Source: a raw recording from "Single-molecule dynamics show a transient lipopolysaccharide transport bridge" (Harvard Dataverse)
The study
The authors follow single dye-labelled subunits (LptA, B, C, D or E) of the machine that carries lipopolysaccharide from the inner to the outer membrane of bacteria (inferred to be live Escherichia coli).

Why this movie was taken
It is one of several recordings of labelled LptB, the cytoplasmic ATPase of the inner-membrane complex, in cells carrying arabinose-inducible extra wild-type LptC, made with uninduced controls. Here arabinose was added, according to the file name (concentration unknown). Yellow to white: LptB by TIRF, lighting only the cell side next to the coverslip; exact tag and dye unknown. Blue: cell bodies from one inverted phase-contrast still taken about 24 s earlier and repeated in every frame, so it cannot show change and may be offset. 150 frames, 0.10 s apart (0 to 15.2 s), the start of a 51 s recording; no stimulus during it. The view is a spot-rich 30.7 µm crop, 0.080 µm per pixel, smoothed, static background subtracted, fixed contrast, no bleach or drift correction. Spots can vanish by bleaching, blinking or leaving the lit zone; some may be dye on the glass. Brightness and spot counts are not comparable between movies.

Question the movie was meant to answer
How do single LptB molecules move when extra LptC is induced, compared with uninduced cells?

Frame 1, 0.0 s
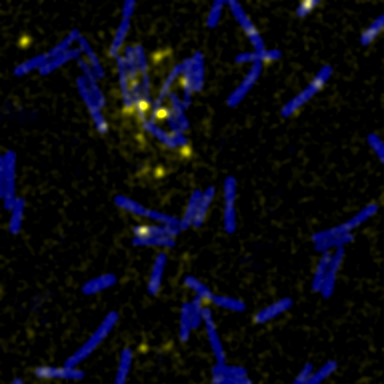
These rod-shaped bacteria, presumably *E. coli*, must keep supplying lipopolysaccharide (LPS) to their outer membrane. From other work, two copies of LptB hydrolyse ATP on the cytoplasmic face of the inner membrane and drive LptF and LptG to extract LPS. The LPS then passes through LptC and a periplasmic bridge of LptA to LptD and LptE, which insert it into the outer surface. LptB has no membrane span of its own, so its motion should mainly report its partners: drifting with LptFG in the fluid inner membrane, or held nearly still when the complex is bridged to the slow-moving outer membrane. Extra LptC could fill more LptFG complexes and favour bridging, or its surplus could compete for LptA; the tracks will have to decide.

At this first moment labelled LptB is sparse, with discrete spots in a few cells, some near a pole and others along the body, while many cells show none. This probably reflects sparse labelling and shallow illumination rather than cells lacking LptB. Several of the brightest spots lie in gaps around the crowded cluster, and one sits well clear of any cell, so some are probably dye on the glass or cells offset from the earlier outline. One frame cannot tell mobile from anchored LptB.

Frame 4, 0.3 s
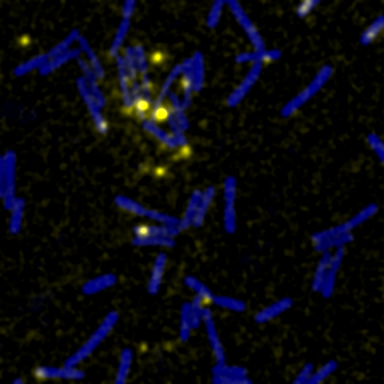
LptB already appears to behave in two ways, as expected if some complexes are held in place while others drift in the inner membrane. Within cell outlines, the spot at the pole of the cell left of the cluster and the one near the end of a cell below it stay put through 0.3 s. That fits LptB anchored through a bridge to the outer membrane, but slow membrane diffusion could look the same over so short a time. The off-cell spot is just as still, so stillness alone does not prove bridging.

Other signal is less settled. In the horizontal cell at the lower edge, a smear along the body gathers toward the pole, a shift of roughly 0.4 µm, probably LptB carried by an unbridged LptFG complex. In the solitary rod right of the cluster, the mid-body spot fades by 0.1 s, weak signal appears nearer one pole, and then it is gone; this could be movement followed by bleaching or loss from the lit zone. Whether extra LptC shifts the balance between these behaviours cannot be judged without longer tracks and the uninduced cells.

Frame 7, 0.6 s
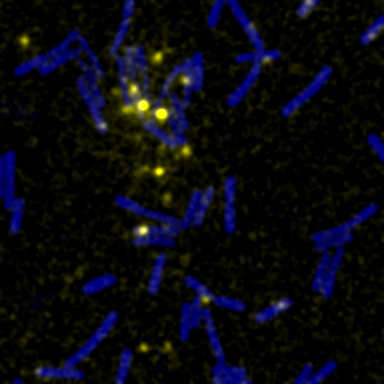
LptB signal flickers on in one more cell beside the held molecules. In the short solitary rod right of the lower cluster, blank at 0.3 s, a compact LptB spot lights in one half of the cell at 0.4 s, nearly fades at 0.5 s and is strong again at 0.6 s within about 0.1 µm of the same place. Returning to one site fits a single labelled molecule that blinks, or dips out of the lit zone, while its complex stays local. It need not have travelled, and an LptB still free in the cytoplasm would be expected to blur along the whole rod rather than reform a spot. A spot likewise sharpens among the cells on the left of the crowded cluster, though overlapping molecules there prevent a secure track.

The spot in the cell below the cluster still holds its place, extending the case for anchoring. The polar spots left of the cluster and at the lower edge dim without visibly travelling, so bleaching or blinking is likelier than release from a bridge.

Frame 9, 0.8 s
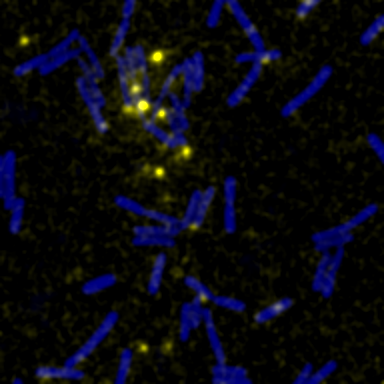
The held LptB in the cell below the cluster drops out within one frame. Its spot is strong at 0.6 s and gone from 0.7 s, with no clear track leaving it, so the dye probably bleached or blinked off. Release of LptB into the cytoplasm, where fast diffusion would blur it, cannot be excluded. Its roughly 0.6 s of stillness is therefore only a minimum binding time. By contrast, LptB at the pole of the cell left of the cluster still holds its place, so its earlier dimming was not a loss.

The mobile LptB in the short solitary rod leaves its position near the pole. The signal shifts about 0.3 µm toward mid-cell by 0.7 s and then lengthens, which suits an unbridged complex drifting in the inner membrane better than lasting capture.

In gaps of the crowded cluster, one spot dims and another brightens without moving. Such switching in place probably reflects dye behaviour rather than complex assembly.

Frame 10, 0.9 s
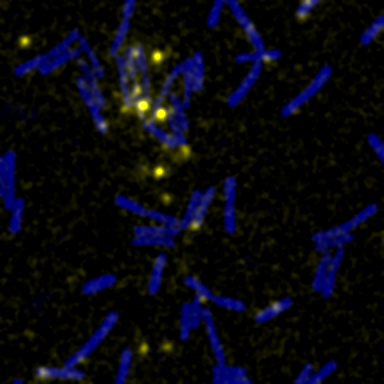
LptB remains split between held and mobile molecules, and this single step mostly tests which changes can be real movement. At the pole of the cell left of the cluster, LptB keeps its place through 0.9 s, lengthening the minimum dwell expected of a complex tethered to the outer membrane, though tethering is still unproven.

In the packed cells of the cluster, one LptB spot weakens and stretches while another appears at the opposite end of the bundle, about 3 µm away. An inner-membrane complex could hardly diffuse that far in 0.1 s, so these are probably different molecules, the second blinking on or entering the lit zone.

LptB signal strengthens again near the pole of the horizontal cell at the lower edge, so its earlier dimming was not simply permanent bleaching; blinking or a mobile molecule returning to the pole fits better. In the short solitary rod, the signal stays near mid-cell while a second, weaker LptB signal begins to show in the other half, a first sign of two molecules in this cell.

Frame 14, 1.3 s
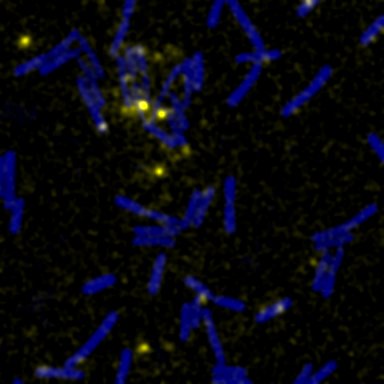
LptB in the short solitary rod is better explained by two slow molecules than by one fast one. One signal stays just past mid-cell while another occupies the opposite half from about 0.9 s, and both are lit together at 1.0 and 1.3 s, roughly 1.4–1.6 µm apart; only their relative brightness swings between them. Each shifts just a few tenths of a µm, which suits two LptB-LptFG complexes diffusing slowly in the inner membrane while their dyes flicker. A free cytoplasmic LptB would look different: cytoplasmic proteins of similar size in E. coli diffuse at roughly 10 µm²/s (PMC9810338), enough to smear over most of the rod within one exposure. In the paired rods below the cluster, LptB signal near the lower end weakens after 1.1 s as another shows near the upper end at 1.2 s, which may equally be two molecules lighting in turn.

LptB at the pole of the cell left of the cluster stays put, flickering but not travelling, so its minimum dwell reaches 1.3 s. The bright spot in the cluster's upper gap falls in steps from 1.0 to 1.2 s, leaving weak signal there, probably dye loss rather than LptB release.

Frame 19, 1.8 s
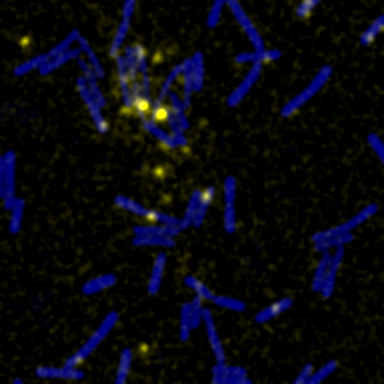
LptB now shows slow or held behaviour inside cells, as expected of molecules bound to membrane complexes. In the slanted rod below the crowded cluster, LptB signal lights at one site by 1.4 s and creeps only about 0.3 µm along the cell through 1.8 s, dipping around 1.6 s and recovering. Recovery so close to the same site argues for dye flicker on a retained molecule. Slow drift of LptB-LptFG in the inner membrane fits the creep; a complex bridged to the nearly immobile outer membrane should stay still, but 0.4 s is too short to tell them apart firmly.

In the short solitary rod, the LptB signal in the other half has faded by 1.5 s, while the one just past mid-cell remains and shifts only about 0.3 µm overall. Its local stay again fits a membrane-bound complex.

LptB also brightens near the upper pole of the adjacent paired rods from 1.7 s, without a visible approach track. At the pole left of the cluster, LptB still holds, raising its minimum dwell to 1.8 s.

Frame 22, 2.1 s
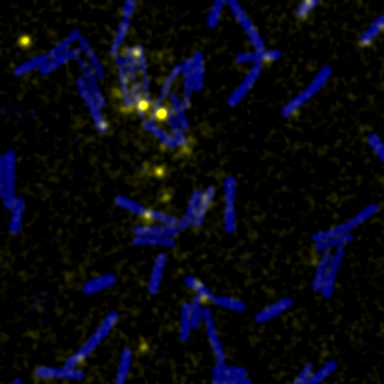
LptB in the slanted rod below the crowded cluster now looks mobile rather than tethered. Its spot moves gradually along the cell axis toward the free pole, about 0.3 µm between 1.8 and 2.0 s, then pauses by 2.1 s. That continuous path within one cell suits an unbridged LptB-LptFG complex diffusing in the inner membrane and weakens the bridged reading of the last note, although a second overlapping molecule could shift the apparent centre.

In the neighbouring paired rods, the compact LptB spot near the upper pole dims from 1.9 s and stretches along the rod by 2.1 s, as if a briefly confined molecule resumed moving, or one dye faded while others remained. LptB in the short solitary rod fades over two frames without a visible exit, so its fate is unknown.

LptB at the pole left of the cluster dips at 1.9 s and recovers in place, raising its minimum dwell to 2.1 s, provided it is the same molecule.

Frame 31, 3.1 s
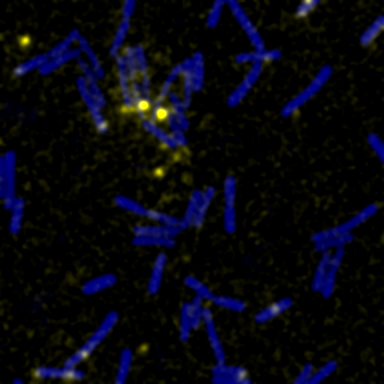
LptB in the slanted rod below the crowded cluster reverses course, as expected for random diffusion rather than directed transport or firm tethering. Its spot travels back along the cell axis by about 0.5 µm between 2.1 and 2.7 s, stays there through 2.9 s, then fades in place to a trace. This supports an unbridged LptB-LptFG complex wandering in the inner membrane; the loss is probably bleaching.

In the long rod above the lower-edge horizontal cell, LptB creeps about 0.4 µm toward the far pole over the second, again slow enough for membrane-bound LptB. The horizontal cell itself shows separate signals near both ends by 3.1 s, most simply two molecules.

LptB reappears in the short solitary rod and stays near mid-cell from 2.7 to 3.1 s. Slow residence fits capture by a membrane complex, although it may be a new molecule. At the pole left of the cluster, LptB still holds, extending its apparent minimum dwell to 3.1 s.

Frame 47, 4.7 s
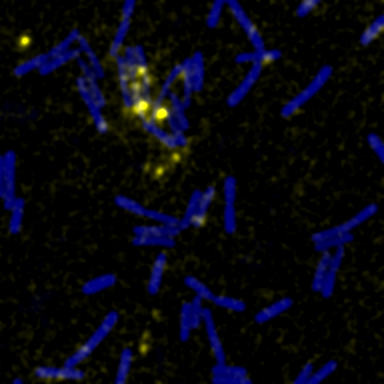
LptB in the short solitary rod now gives a continuous journey, as expected of an unbridged complex diffusing in the inner membrane. Its spot slides steadily from near mid-cell, about 0.4 µm toward one pole by 3.6 s, then covers the remaining 0.8 µm faster, reaching the pole by 4.2 s and vanishing by 4.5 s. It is followed in almost every frame with no second spot in the cell, so one molecule is the simplest reading. The pace suits LptB-LptFG, and the earlier mid-cell stay was probably slow drift rather than a bridge. Bleaching or exit around the curved pole could explain the loss.

At the pole left of the cluster, LptB holds to 4.7 s despite flicker. It wanders no more than dye spots lying off the cells, far less than free roaming of the polar cap would allow, so it is anchored to something: an outer-membrane bridge, or the glass beneath. Signal also persists where the short rod crosses the branched chain.

In the packed upper bundle, two LptB spots about 1.3 µm apart appear by 4.2 s and largely stay put. The brightest gap spot drops to about half at 3.4 s and recovers in place by 3.8 s, probably one of several dyes blinking.

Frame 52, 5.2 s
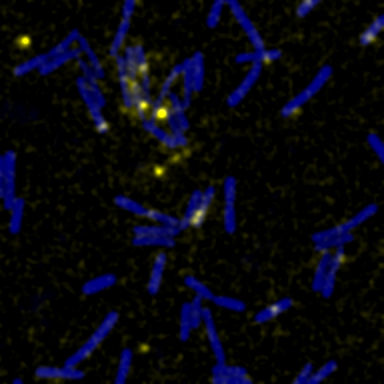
LptB keeps dividing between sites of long residence and brief visits. At the pole left of the cluster it stays in place, extending the apparent dwell to 5.2 s, and where the short rod crosses the branched chain it also holds. Bridging to the outer membrane would do this, though both sites are as motionless as off-cell dye, so dye stuck to the glass remains possible.

In the paired rods below the cluster, LptB is faint at 4.8 s, builds near the lower pole from 5.0 s and lies as two close spots by 5.2 s, most simply two neighbouring molecules. LptB in the rod at the upper-right edge gathers toward its lower pole by 5.0 s and stays there, while a weak fixed signal persists farther up, so that cell also holds more than one source. The gathered spot fits unbridged LptB-LptFG slowing or being captured. In the chain of rods at the right, LptB lights beside one rod from 4.9 s and keeps its site. In the short solitary rod, LptB reappears near mid-cell by 5.2 s, with no approach track.

In the packed bundle, a middle spot sharpens by 4.9–5.0 s and then fades in place, a stay too short to separate unbinding from blinking.

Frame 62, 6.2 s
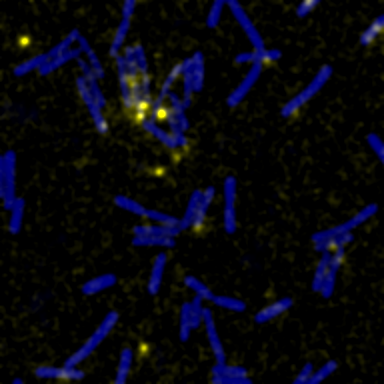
LptB shows again that neighbouring molecules can behave differently. In the paired rods below the cluster, two close spots are resolved at 5.4 s, then merge into a bright patch near the lower pole by 5.7 s. This collapses by 5.9 s, leaving weak signal along the rod and at the pole: probably one dye lost, or a complex moving off. In the short solitary rod, LptB stays near mid-cell until 5.8 s, then weakens and becomes diffuse by 6.2 s, which fits release into faster motion or partial bleaching.

LptB in the rod at the upper-right edge splits. One signal leaves the lower-pole region after 5.3 s and climbs about 0.9 µm by 5.9 s, while another remains near the pole; both are lit at 6.2 s, about 1 µm apart. The first suits an unbridged complex drifting in the inner membrane, the second a longer stay, in different molecules.

In the chain of rods at the right, one LptB spot keeps its site while another creeps about 1 µm along its rod from 5.2 to 6.2 s, again at membrane pace. LptB still holds at the pole left of the cluster and at the crossing, extending both apparent dwells to 6.2 s. New LptB signal appears in the lower-edge horizontal cell by 5.9 s and lingers, without a visible approach.

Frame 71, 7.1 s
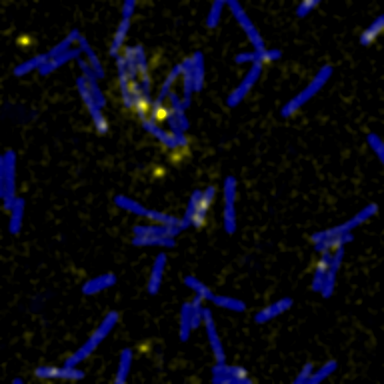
LptB keeps exchanging confinement for motion, with several molecules per cell. In the rod at the upper-right edge, signal strengthens again nearer the lower pole at 6.8 s and lingers there to 7.1 s, but a second spot about 1 µm farther up is lit with it at 6.9 and 7.0 s. The change may therefore be one molecule brightening as much as an unbridged LptB-LptFG complex returning, and the track is not secure.

In the upright paired rods beside the lone upright rod, LptB builds near the lower end from 6.7 s, then appears as two spots roughly 1.3 µm apart by 7.1 s. Being lit together, these are probably two molecules rather than one that jumped. In the chain of rods at the right, the spot that had held its site since 4.9 s is lost by 6.4–6.5 s, while LptB appears in the neighbouring rod by 6.7 s and stays near that site to 7.1 s, too briefly to call bridging.

LptB at the pole left of the cluster and at the short-rod crossing still holds, extending both apparent dwells to 7.1 s. One of two neighbouring cluster spots vanishes in place by 6.5 s, probably bleaching; isolated off-cell spots also fluctuate, so brightness alone cannot report unbinding.

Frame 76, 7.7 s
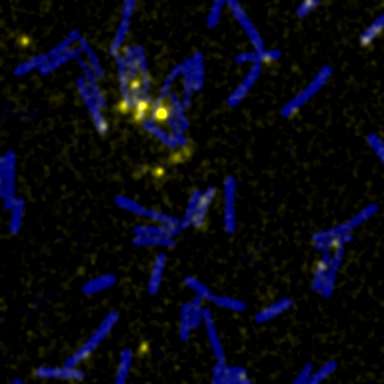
LptB in the crowded upper bundle now lights at more sites than one wandering molecule could explain. A mid-bundle spot sharpens by 7.5 s and holds to 7.7 s while separate signal builds beside the bundle's lower ends, so several molecules are probably entering the lit zone or blinking on; assembly of new LPS-export complexes need not be involved.

Elsewhere membrane wandering continues. LptB in the rod at the upper-right edge is stretched along the cell around 7.3–7.5 s, then gathers at the lower pole by 7.6–7.7 s, about 0.5 µm from its 7.1 s position, while a second signal stays lit farther up. The shift fits slow inner-membrane diffusion, and the second signal shows that the two are separate molecules. In the upright paired rods, LptB stays toward the upper end and weakens from about 7.6 s without moving off, consistent with partial dye loss.

LptB at the pole left of the cluster and at the short-rod crossing still holds, extending both apparent dwells to 7.7 s. Two off-cell spots dim around 7.3 s and recover in place, confirming that brief dips need not mean unbinding.

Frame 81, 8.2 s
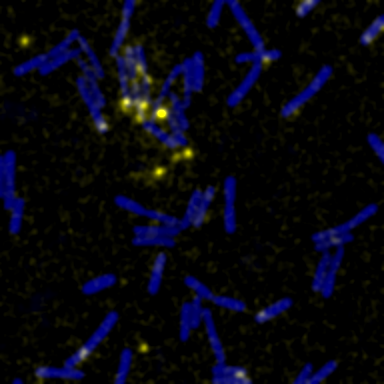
LptB signals in the chain of rods at the right are lost together. Signal at two sites about 2 µm apart persists through 7.9 s, then both sharp spots collapse by 8.0 s, leaving only weak signal near the upper one. The lower had stayed about 1.3 s. Near-simultaneous loss may be coincident blinking or bleaching, so it is poor evidence for bridges breaking.

In the packed upper bundle, the mid-bundle LptB spot breaks into weaker signals from 7.8 s, and signal lies farther up the bundle by 8.2 s. Membrane drift could explain this, but overlapping cells and several molecules prevent a track. LptB in the rod at the upper-right edge stays within about 0.2 µm of its place near the lower pole to 8.2 s, while another signal is lit about 1.3 µm farther up at 8.0–8.2 s, so the two are different molecules and the lower one is the more settled.

LptB in the long rod above the lower-edge horizontal cell strengthens by 7.8 s and stays near that site to 8.2 s, too briefly to separate bridging from slow diffusion. At the pole left of the cluster and the short-rod crossing, LptB still holds, extending both apparent dwells to 8.2 s.

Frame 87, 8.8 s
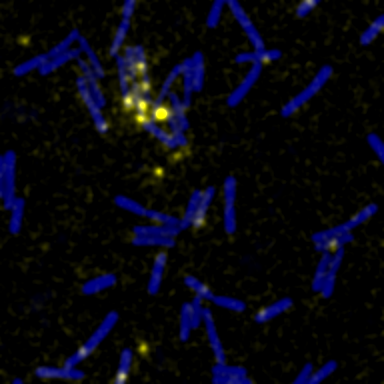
LptB returns to a site that looked vacated, so disappearance is a poor measure of unbinding. In the chain of rods at the right, a compact spot reforms by 8.4 s close to the weak signal left at 8.0 s and stays through 8.8 s. This supports blinking as one cause of that collapse, although a mobile complex or a new molecule could have arrived there.

In the upright paired rods, faint LptB signal spread along the cells gathers near the lower end at 8.4 s, then shows toward both ends at 8.5 s, again favouring at least two molecules. LptB in the long rod above the lower-edge horizontal cell stays within about 0.1–0.2 µm, a dwell now near 1 s, which suits retention better than free wandering.

Beside the packed bundle, one LptB spot brightens in place by 8.6 s while another below the cluster fades by 8.7 s, probably dye switching. LptB at the pole left of the cluster, though dimmer, and at the short-rod crossing still holds, extending both apparent dwells to 8.8 s.

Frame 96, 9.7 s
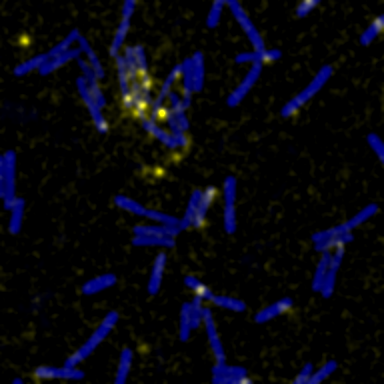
LptB in the short solitary rod shows why a spot changing ends need not be one complex travelling. Signal near its lower pole at 8.8 s spreads along the cell, and by 9.1 s and again at 9.4 s both halves are lit together; only the opposite half stays bright at 9.7 s. At least two molecules, one bleaching or blinking, explain this better than a single fast LptB. The upright paired rods behave similarly: LptB builds at the upper end from 9.2 s and stays there, while the lower signal fades and returns.

LptB in the long rod above the lower-edge horizontal cell creeps roughly 0.4 µm toward the lower pole before vanishing by 9.7 s. That tempers my suggestion of retention and favours slow membrane diffusion. In the kinked rod above the lower group of cells, an LptB signal faintly visible at 8.8 s strengthens from 9.3 s and keeps its site within about 0.3 µm, a stay near 1 s that a bridged complex or a slow one would both give.

LptB at the pole left of the cluster and at the short-rod crossing still holds, extending both apparent dwells to 9.7 s.

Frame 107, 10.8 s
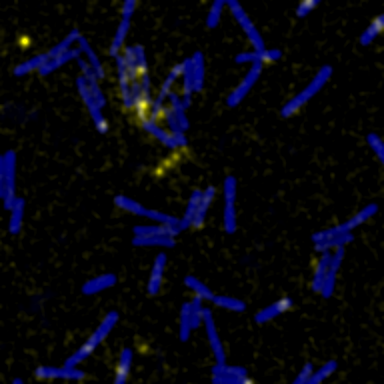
LptB in the long rod above the lower-edge horizontal cell reappears by 9.9 s near where it was lost and creeps back up the rod, roughly 0.8 µm by 10.8 s. If it is the same molecule, its earlier loss was a blink, and the reversal suits unbridged LptB-LptFG diffusing in the inner membrane.

In the kinked rod, LptB holds until 10.3 s, is joined by a second spot about 1 µm away at 10.3–10.4 s, and both are gone by 10.6 s. Loss of dyes, or release into faster motion, would both fit. LptB in the short solitary rod stays in the same half to 10.8 s, its steadiest stay so far. In the small upright rod near the lower edge, LptB lights at 10.3 s and stays local until 10.7 s.

The brightest gap spot in the cluster falls to about half by 10.7 s, so it probably carries at least two dyes. Below the cluster, an off-outline row of spots fills in to about 2.8 µm, so it may be a rod the earlier phase image missed; yet each spot is as motionless as isolated off-cell dye. LptB at the pole left of the cluster and at the short-rod crossing still holds, extending both apparent dwells to 10.8 s.

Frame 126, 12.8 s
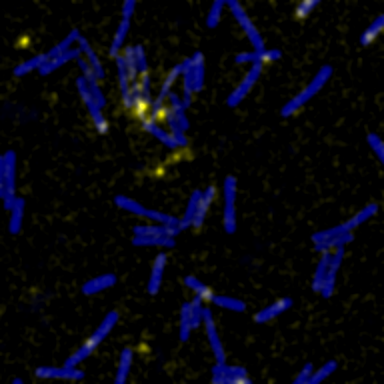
LptB in the small upright rod near the lower edge gives one of the clearest membrane tracks. It moves about 0.9 µm toward the upper end from 10.7 to 11.3 s, turns back about 0.4 µm, slows between 11.5 and 11.8 s, edges lower and is gone after 12.2 s. A path that reverses and pauses within one cell suits an unbridged LptB-LptFG complex diffusing in the inner membrane; the abrupt end is probably bleaching.

In the kinked rod, LptB reappears by 11.7 s close to the site lit until 10.4 s, without a visible approach, and creeps at most about 0.5 µm to 12.8 s. That slowness suits a membrane complex, bridged or drifting, rather than free cytoplasmic LptB.

In the rod at the upper-right edge, a faint LptB signal shows near the lower pole from 11.0 s, then strengthens about 0.7 µm inward and lingers to 12.8 s, while the fixed signal farther up remains, so no single molecule crossed the cell. In the long rod, LptB fades by 11.1 s and reappears by 12.3 s close to its former site, compatible with blinking.

LptB in the short solitary rod keeps its site to 12.4 s; by 12.8 s it weakens while faint signal also lights the opposite pole, favouring two molecules. At the pole left of the cluster and at the short-rod crossing, LptB holds to 12.8 s.

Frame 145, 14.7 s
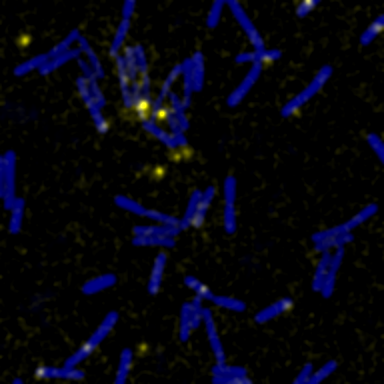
LptB now separates more clearly by how far it strays. In the long rod and the kinked rod, LptB stays within roughly 0.5 µm from 12.8 to 14.7 s, dimming and recovering near the same site, so the kinked-rod stay now approaches 3 s. Free cytoplasmic LptB should not linger so locally; an outer-membrane bridge or slow membrane drift would both fit, and the long rod's earlier wandering favours drift there.

In the two rods at the upper-right corner, each has a fixed LptB signal that has not moved since the start and a separate mobile one. In the right rod, the mobile signal near the lower pole fades by 13.5 s and another lights beside the fixed one from 14.3 s. In the left rod, it edges about 0.5 µm toward the fixed signal and merges with it by 14.7 s. So the change there is exchange and slow drift among several molecules, not one complex crossing each cell. In the short solitary rod, the two-ended signal fades by 13.7 s, then LptB shows near one pole from 14.1 s, perhaps a survivor or a replacement.

The small upright rod near the lower edge lights at 13.7 s and is blank by 14.1 s, too brief to interpret. At the pole left of the cluster and at the short-rod crossing, LptB holds to 14.7 s.

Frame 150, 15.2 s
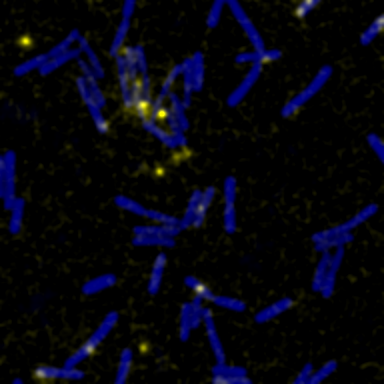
LptB ends this stretch still divided between molecules that stay local and molecules that roam. At the pole left of the cluster and at the short-rod crossing it holds to 15.2 s, and in the kinked rod it flickers but shifts only about 0.2 µm, taking that stay to roughly 3.5 s. Outer-membrane bridging would explain such dwells. The first two sites, though, have not moved measurably and have not dimmed in 15 s, just like off-cell spots, so dye fixed to the glass explains them as well; the kinked-rod signal, which creeps, may be a slowly drifting complex.

In the left of the two upper-right corner rods, a mobile LptB signal separates from the fixed one by 14.9 s and is compact about 0.8 µm from it by 15.1 s. With both lit, these are two molecules, the mobile one fitting unbridged LptB-LptFG. In the upright paired rods, LptB keeps a mid-cell site through 15.2 s while a weaker signal near the lower end, lit at 14.7 s, fades: again two molecules. LptB at the pole of the short solitary rod collapses by 14.9 s, through bleaching, blinking or release.

Both behaviours therefore occur with LptC induced; whether extra LptC changes their balance needs the uninduced tracks.

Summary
LptB hydrolyses ATP to power LPS extraction from the inner membrane. Because it has no membrane span, its motion probably reports its partners: drifting with LptFG, or held when a bridge reaches the outer membrane, where LPS and proteins are immobile (PMC11912417). With LptC induced, LptB both stayed put and roamed. At the pole of the cell left of the cluster, and where the short rod crosses the branched chain, signal persisted at one site from 0 to 15.2 s without net movement or dimming. LptB in the slanted rod moved one way, then reversed (1.8–2.7 s). In the short solitary rod it slid about 1.2 µm to the pole (3.1–4.2 s), in the long rod it crept both ways (8.8–10.8 s), and in the small upright rod it went out 0.9 µm and partly back (10.7–12.2 s). Elsewhere, as in the short solitary rod at 1.0, 1.3 and 9.1 s and at the upper-right edge, two molecules were lit together, so many apparent journeys or jumps were exchanges. Blinking also made disappearance a poor sign of unbinding. No population-wide shift was evident over the recording.

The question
The movie answers partly. With extra LptC induced, most tracked LptB inside cells moves slowly, with a median apparent diffusion near 0.04 µm²/s, far below the roughly 10 µm²/s of free cytoplasmic proteins (PMC9810338), so it is probably bound to membrane complexes. The slanted rod (1.8–2.9 s) and the small upright rod (10.7–12.2 s) show this best. The pole left of the cluster (0.0, 1.3, 5.2, 8.8 and 15.2 s) shows held behaviour best, but its stillness matches off-cell spots, so it does not prove bridging. Three other induced recordings give similar medians (about 0.035–0.042 µm²/s); one uninduced recording gives about 0.02–0.03 with an overlapping range, and a second has too few tracks. No effect of extra LptC is resolved in these short stretches, and LptC level is not measured. Comparing diffusion coefficients and dwell times across many more induced and uninduced cells would decide.

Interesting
1. LptB signal persists at one pole for at least 15.2 s without moving or bleaching. It could be a bridged complex, but off-cell spots behave identically, so dye on the glass is as likely; roaming within the polar cap is not, because it would show as movement. Confidence in the persistence is high, in a bridge low. Compare polar and sidewall dwell times, with LptA depleted and with glass-bound dye as a stationary control.

2. LptB pauses and then moves again, as in the small upright rod (still at 10.3–10.7 s, moving by 11.3 s, slow again at 11.5–11.8 s). Pauses could be failed bridging attempts, encounters with LPS or LptA, or simply chance during diffusion. Confidence is low to moderate. Two-colour tracking of LptB with LptA, and tests with ATPase-dead LptB, would help; shorter exposures would show whether the pauses are real.

3. LptB signal visits the region within about 1 µm of the bend in the kinked rod three times (0–3.5, 8.7–10.5 and 11.7–15.2 s), with gaps between. If the bend is a division site, export complexes might gather there, but LPS insertion in *E. coli* is reported to be widespread rather than septal (PMC11912417), so return of one blinking molecule, or chance, is as likely. This is a guess from one cell, and overlapping neighbours may contribute. Map LptB positions against a septal marker and fresh phase images.

